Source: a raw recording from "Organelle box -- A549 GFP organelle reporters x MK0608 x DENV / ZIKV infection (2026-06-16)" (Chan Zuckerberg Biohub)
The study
Live A549 human lung adenocarcinoma cells, each well with one GFP organelle marker and one mCherry virus reporter, were filmed with or without dengue or Zika virus, and with the replication inhibitor MK-0608 or its solvent DMSO. The collection allows organelles and reporter to be compared across these arms.

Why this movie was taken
It is one of nine fields of the uninfected, DMSO control for this marker; fields may overlap. Top left: GFP-SEC61B (endoplasmic reticulum). Top right: label-free phase, one plane. Bottom left: mCherry pAL40, a dengue infection sensor; from general knowledge, such sensors are ER-anchored and move into the nucleus when cut by viral protease. Bottom right: merge, GFP green, mCherry magenta. Spinning-disk confocal, 0.353 µm per pixel. Four frames, 0, 6, 12 and 18 h after the first; cells may move, divide or detach unseen between them. GFP is a maximum projection that may not span the full cell depth. Fluorescence has fixed contrast and gamma 0.7, and bright parts can saturate. Bleaching, drift and focus are uncorrected. The field was not chosen for what it shows.

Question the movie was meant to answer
Without virus or drug, how do the ER marker, the sensor's distribution and the cells look over 18 h, and does anything change?

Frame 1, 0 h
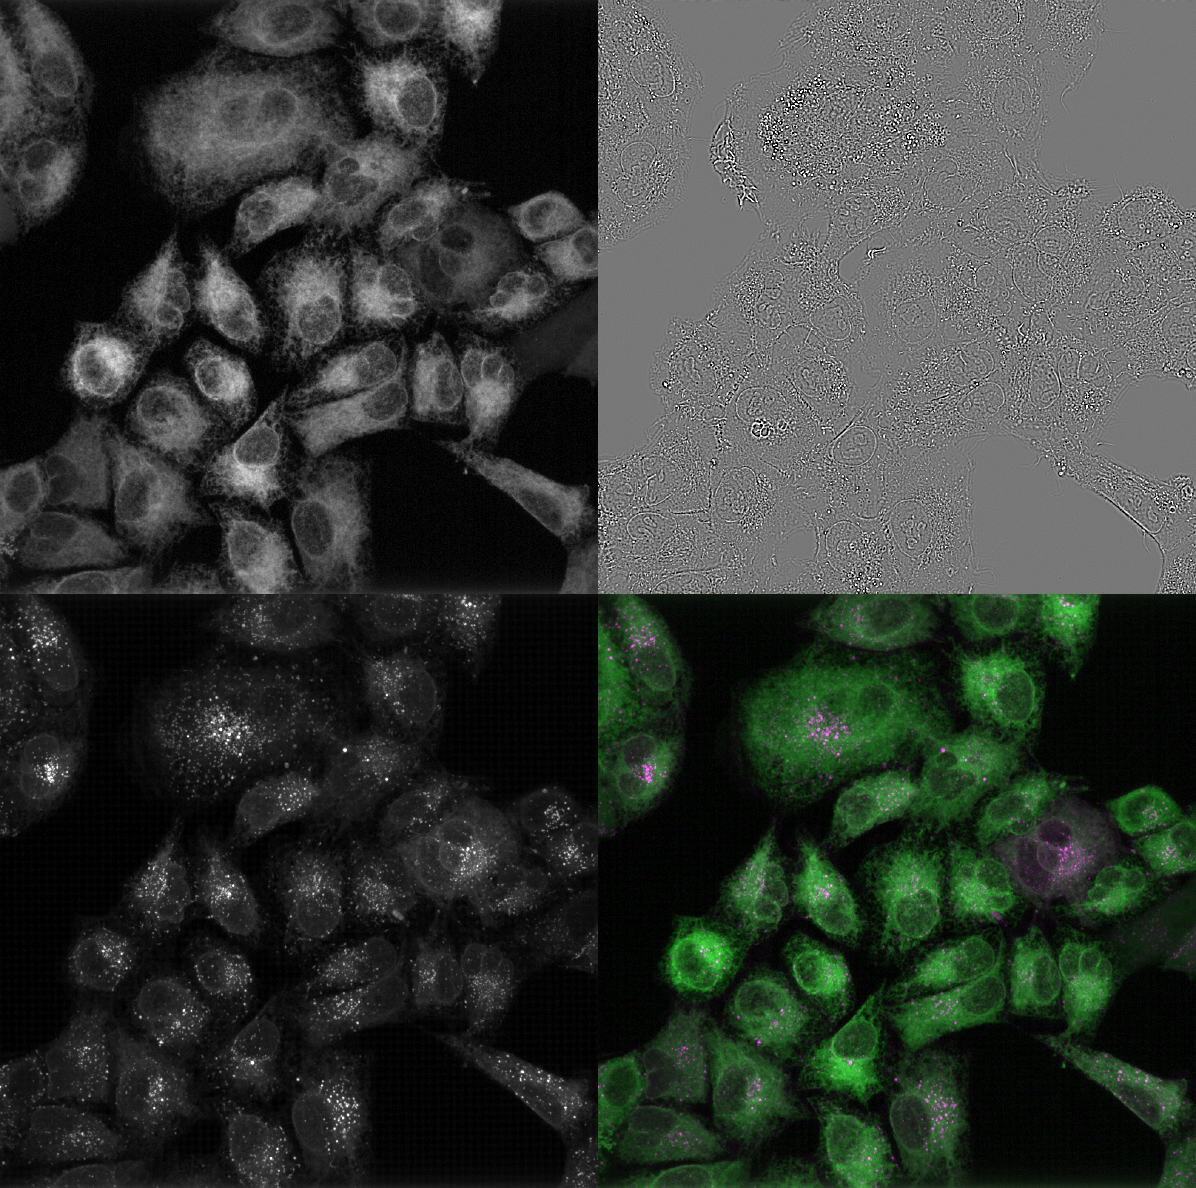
These A549 cells are making and maintaining a continuous ER, the membrane system where secretory and membrane proteins enter through the Sec61 channel. GFP-SEC61B, a subunit of that channel, marks the nuclear envelope as a rim, dense sheets beside the nucleus and a lacy network thinning toward the cell edge. Dengue and Zika remodel this membrane to replicate, so this well sets the uninfected baseline.

The sensor appears uncut: mCherry forms a faint reticular haze and nuclear rims, as expected for an ER-anchored protein, and no nucleus stands out as filled. Its brightest signal is instead in puncta clustered beside many nuclei, where SEC61B shows no matching spots. These are probably lysosomes or late endosomes holding turned-over sensor, since mCherry stays fluorescent in lysosomes (PMC3931630); aggregates are possible, and no lysosome marker is present to decide.

The cells are spread and attached in a subconfluent sheet, with about a quarter of the field bare, so there is room to grow and migrate. They are not uniform. One very broad cell is rich in granules and has two nuclei, one partly veiled by ER, and several nuclei elsewhere are lobed. One large cell, or two overlapping cells, with apparently two nuclei has little SEC61B but a relatively strong sensor haze. A few cells bordering gaps show only a dim uniform glow in the SEC61B channel, with no nuclear rim or network, so they probably express little or no marker. The two transgenes therefore seem to be expressed independently.

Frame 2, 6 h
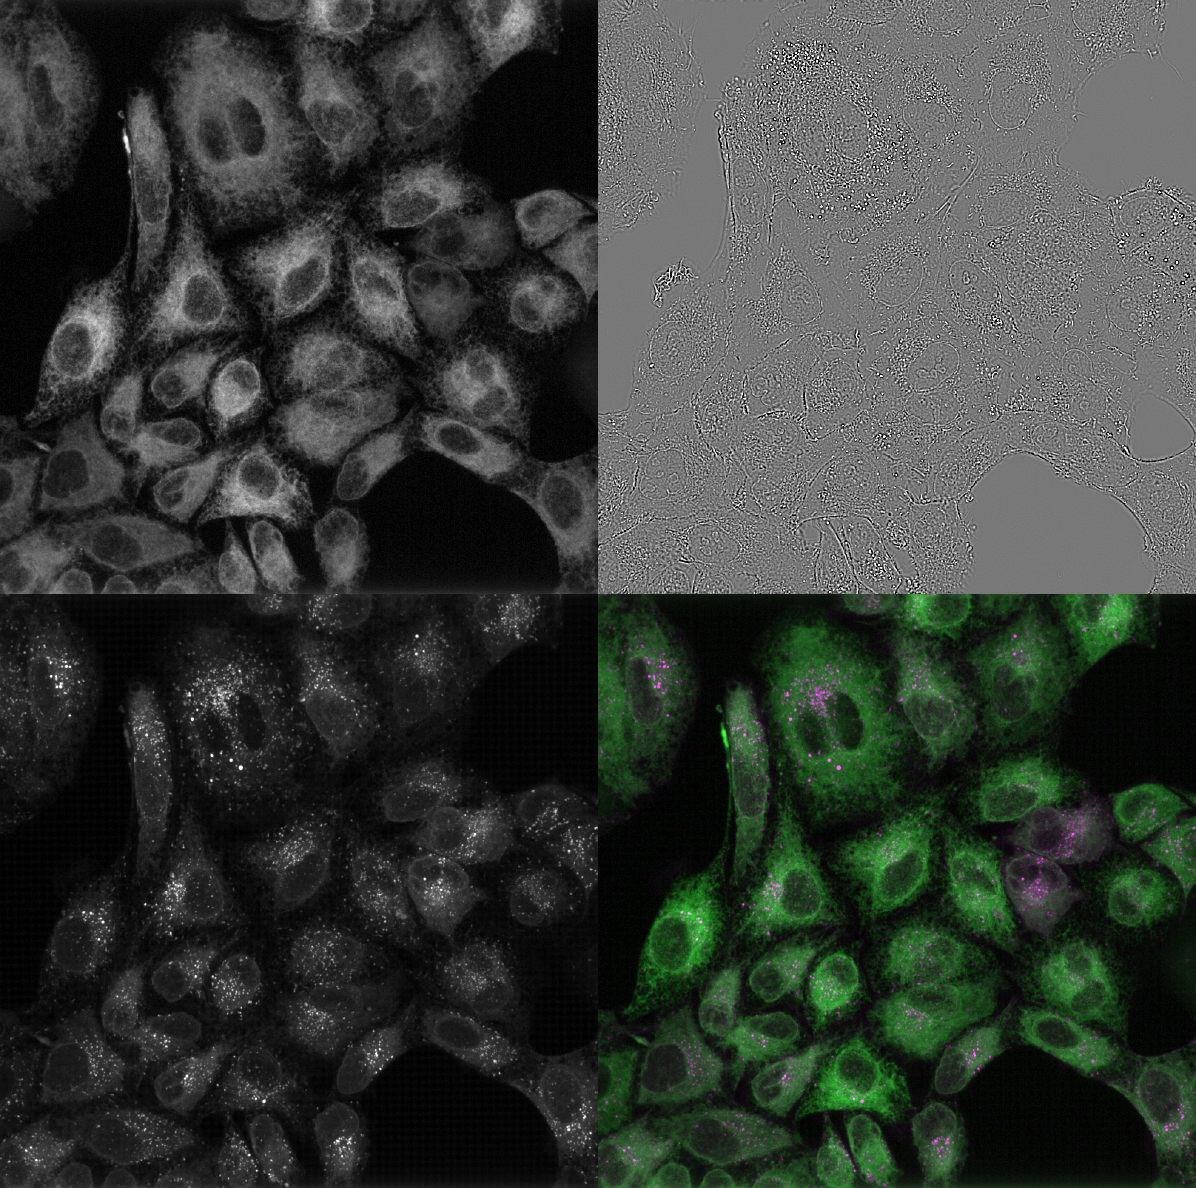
The cells have rearranged extensively while keeping their ER intact, the normal behaviour of motile A549 cells in an open sheet. They have also begun to cover bare ground, which falls from about 23% to 16% of the field, mostly by advance into the largest gap; the lower gap has hardly shrunk. Most neighbours have changed, so few cells can be matched across 6 h. One cell bordering the largest gap is now strongly elongated, and beside it a thin SEC61B-positive process leads back to a cell below, probably a trailing tail or protrusion.

Two adjacent cells now share the low-SEC61B, high-sensor profile seen at 0 h where two nuclei lay close together. Two overlapping cells moving apart is the simplest reading, though an unseen division is possible; their matching profile suggests sisters. The broad granular cell has turned and flattened around its two nuclei, which both now stand out from the ER. Clusters of small cells lower down could reflect division or immigration.

SEC61B still outlines nuclear envelopes and networks, and sensor puncta remain perinuclear with no nucleus filled. Motility and shape change alone therefore do not mimic the expected infection signal.

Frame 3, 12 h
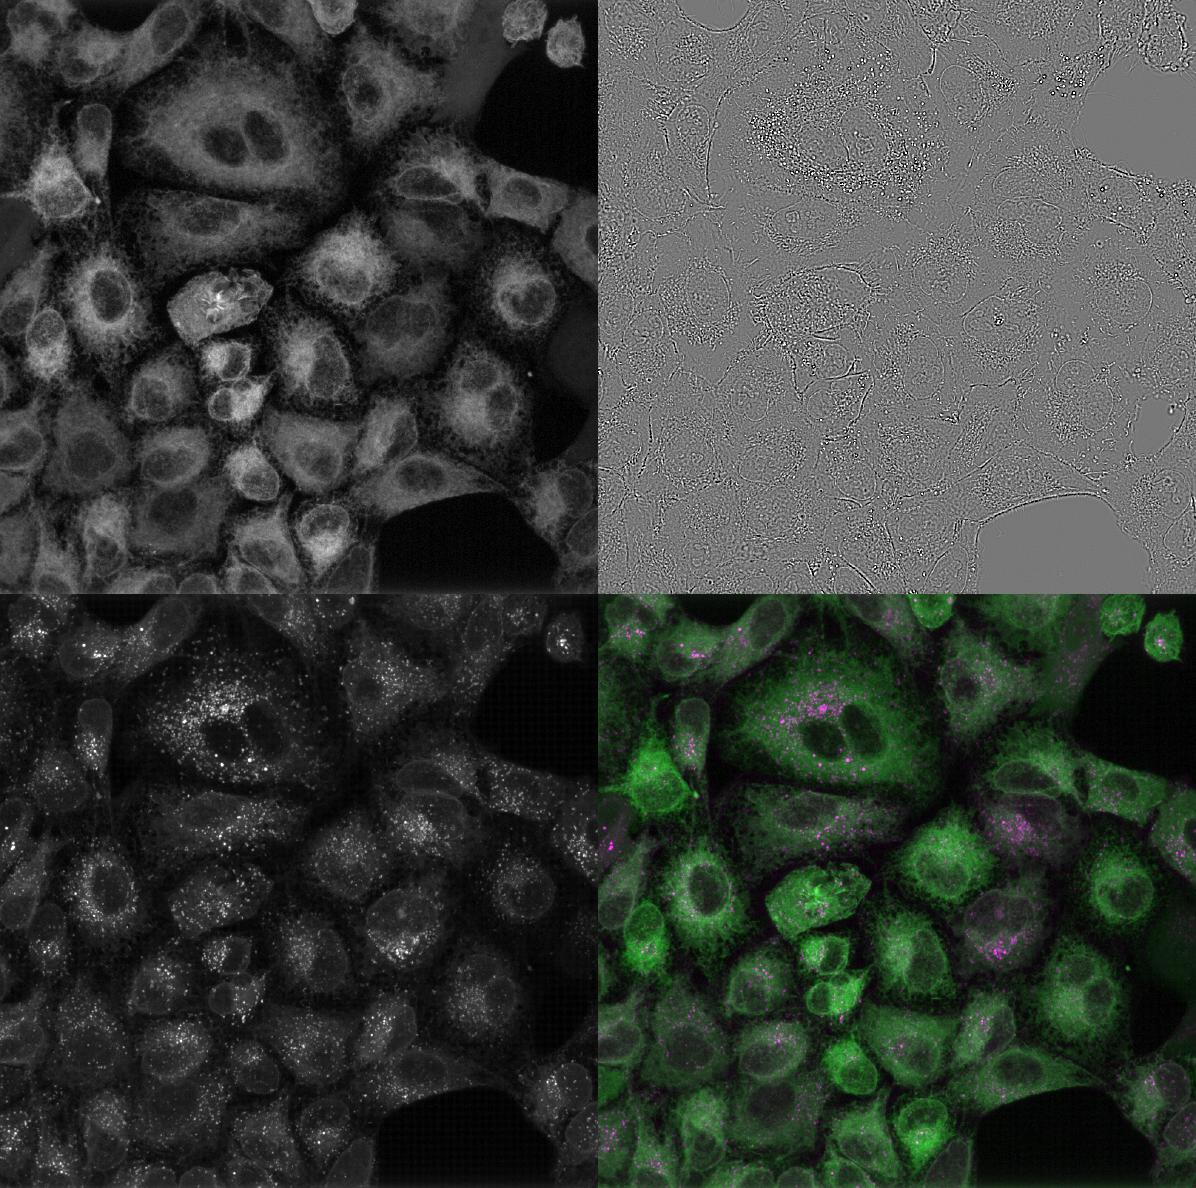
The A549 sheet is closing its gaps while keeping a normal ER. Bare ground falls from about 16% to 7% of the field: the largest gap is essentially closed and the lower gap has narrowed by about a third, through spreading, migration and probably division. Part of the newly covered area belongs to cells without a SEC61B network, seen as a dim uniform glow beside the upper gap and at the margins. The elongated cell is no longer stretched out; a short, tailed cell near its old position may be the same one after retraction.

Two small, SEC61B-bright cells lie close together in the middle, possibly recent daughters, although no mitosis was followed. Just above them, an angular cell has lost its nuclear rim; bright SEC61B bundles gather near its centre around ER-free patches, and thin fibres tether its contracted margin. This fits early mitosis, when the nuclear envelope disassembles and ER is displaced from the spindle region, with the tethers as retraction fibres. Stress or early death is less likely but not excluded, since neither DNA nor spindle is labelled. Two similar-sized, small, rounded cells at the edge of the upper gap could be late in division or losing attachment.

The broad cell keeps its two nuclei, and the low-SEC61B pair keeps its profile while spreading, so these are lasting cell-to-cell differences. Sensor puncta stay mostly perinuclear and no nucleus is filled, so even the ER pattern without a nuclear rim occurs without the expected infection signal.

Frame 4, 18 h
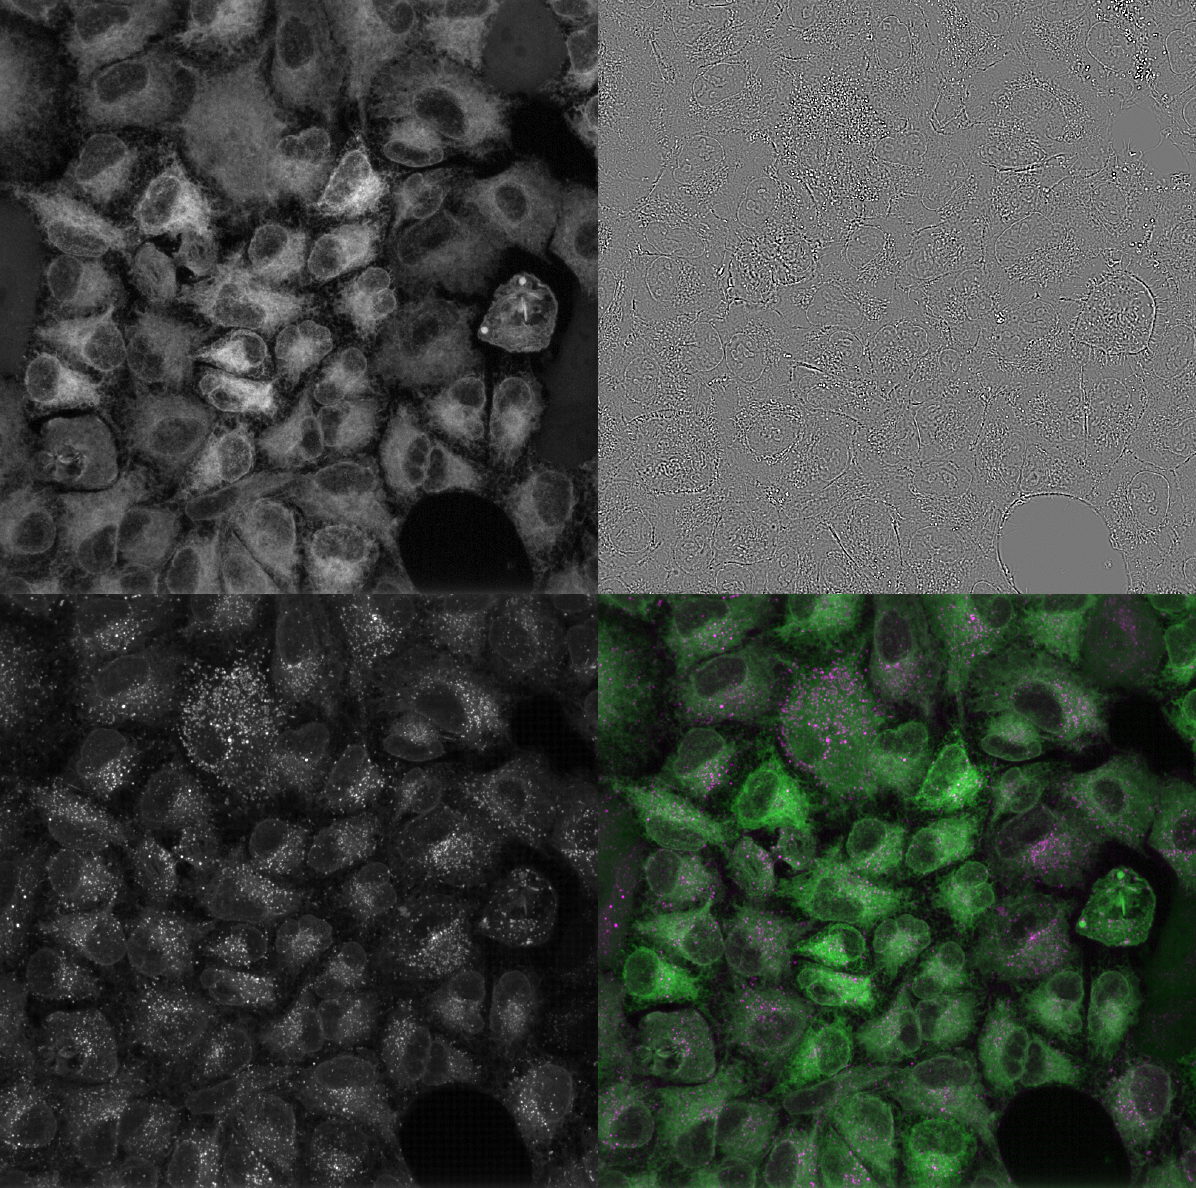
The A549 sheet has become denser while its sensor still appears uncut. About 60 nuclei now share the field, against about 38 at the start, and bare ground is down to about 3%. Cells are smaller and many lie in close pairs, which points to division, with immigration possible. The right-hand gaps are largely filled, some by cells without a SEC61B network, and the lower gap has shrunk to a rounded hole. The two small SEC61B-bright cells probably remain side by side, now larger with clear nuclear rims and networks, which strengthens the daughter-cell reading. The two rounded cells are no longer seen as such; cells with nuclear rims lie nearby, but their fate is untraced.

The broad granular cell has probably contracted and thickened. A similarly granular cell near its old site is far more compact, with blurred SEC61B, scattered puncta and one faint nucleus. Crowding, rounding or stress could explain this.

Two sharp-edged cells now show streaky SEC61B without a clear nuclear rim. One is contracted, fringed with retraction fibres and has a bright membrane bar between ER-free patches, so mitosis is likely; the other is less certain. Two small, coarse-textured cells without clean rims lie near the site of the 12 h streaky cell, and could be its daughters or unhealthy cells.

The low-SEC61B pair persists. Sensor signal averaged over cell-covered area is about a third above 0 h while SEC61B is nearly unchanged. This is a rise in haze as well as puncta, probably sensor accumulation, with crowding or focus possible contributors. With no nucleus filled, crowding, brighter sensor and occasional mitotic-looking ER belong to the uninfected baseline.

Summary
Uninfected A549 cells kept a continuous ER while moving, spreading and filling an open sheet. GFP-SEC61B, part of the channel through which proteins enter the ER, marked nuclear envelopes, perinuclear sheets and peripheral networks at every time point. Bare ground fell from about 23% of the field at 0 h to 16% at 6 h, 7% at 12 h and 3% at 18 h, and nuclei rose from about 38 to about 60. By 6 h most neighbours had changed and one cell was strongly elongated; by 12 h the largest gap was essentially closed; by 18 h smaller cells packed the centre. Division probably contributed much of the increase, with immigration possible, but no division was followed from start to finish.

The sensor stayed in a faint reticular haze, nuclear rims and mainly perinuclear puncta, probably lysosomes or late endosomes. No nucleus filled with mCherry, as expected without viral protease. The broad granular cell showed two nuclei from 0 to 12 h and had probably contracted by 18 h. Streaky SEC61B without a clear nuclear rim, in probably mitotic cells, appeared in one cell at 12 h and at least two at 18 h. A few cells showed no SEC61B network at any time.

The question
The movie answers the question partly. All four frames show the baseline: most cells have a reticular ER and nuclear rim, and the sensor does not fill nuclei. In two dengue-infected fields of the same experiment most nuclei had filled by 18 h, so the signal would have been recognised here. Density, cell shape and neighbours change clearly. Sensor signal averaged over cell-covered area also rises by about a third while SEC61B stays nearly constant, so brightness alone does not report infection; nuclear filling does. Infected cells should be compared with controls of similar density and time.

Six-hour gaps prevent secure tracking and hide division, death and migration. The sensor rise cannot be bleaching, but accumulation, crowding and focus are not separated; smaller changes are not interpretable. One field cannot establish how common the rare states are, or show DMSO's own effect.

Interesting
1. A low-SEC61B, high-sensor pair persists from 6 to 18 h, and two nuclei with this profile already lay together at 0 h. This could be inherited transgene expression. Persistence is fairly sure, sisterhood less so. Frequent imaging with a nuclear marker would test lineage; sorting and regrowing such cells would test heritability.

2. Streaky SEC61B without a nuclear rim (12 and 18 h) most likely means mitosis: bright membrane bundles border ER-free patches, and the clearest cells are contracted with retraction fibres. Stress or death remains possible, especially for the less contracted cell and two coarse-textured cells at 18 h. DNA and tubulin dyes, a death dye and z-stacks every few minutes would separate these.

3. The broad granular cell's puncta are clustered near its nuclei through 12 h; in its probable 18 h successor they are scattered as the cell becomes compact. Rounding, stress or mitotic entry could redistribute lysosomes, but a neighbouring cell may have replaced it, so confidence is low. LysoTracker or LAMP1 with continuous tracking would test organelle identity and cell continuity.

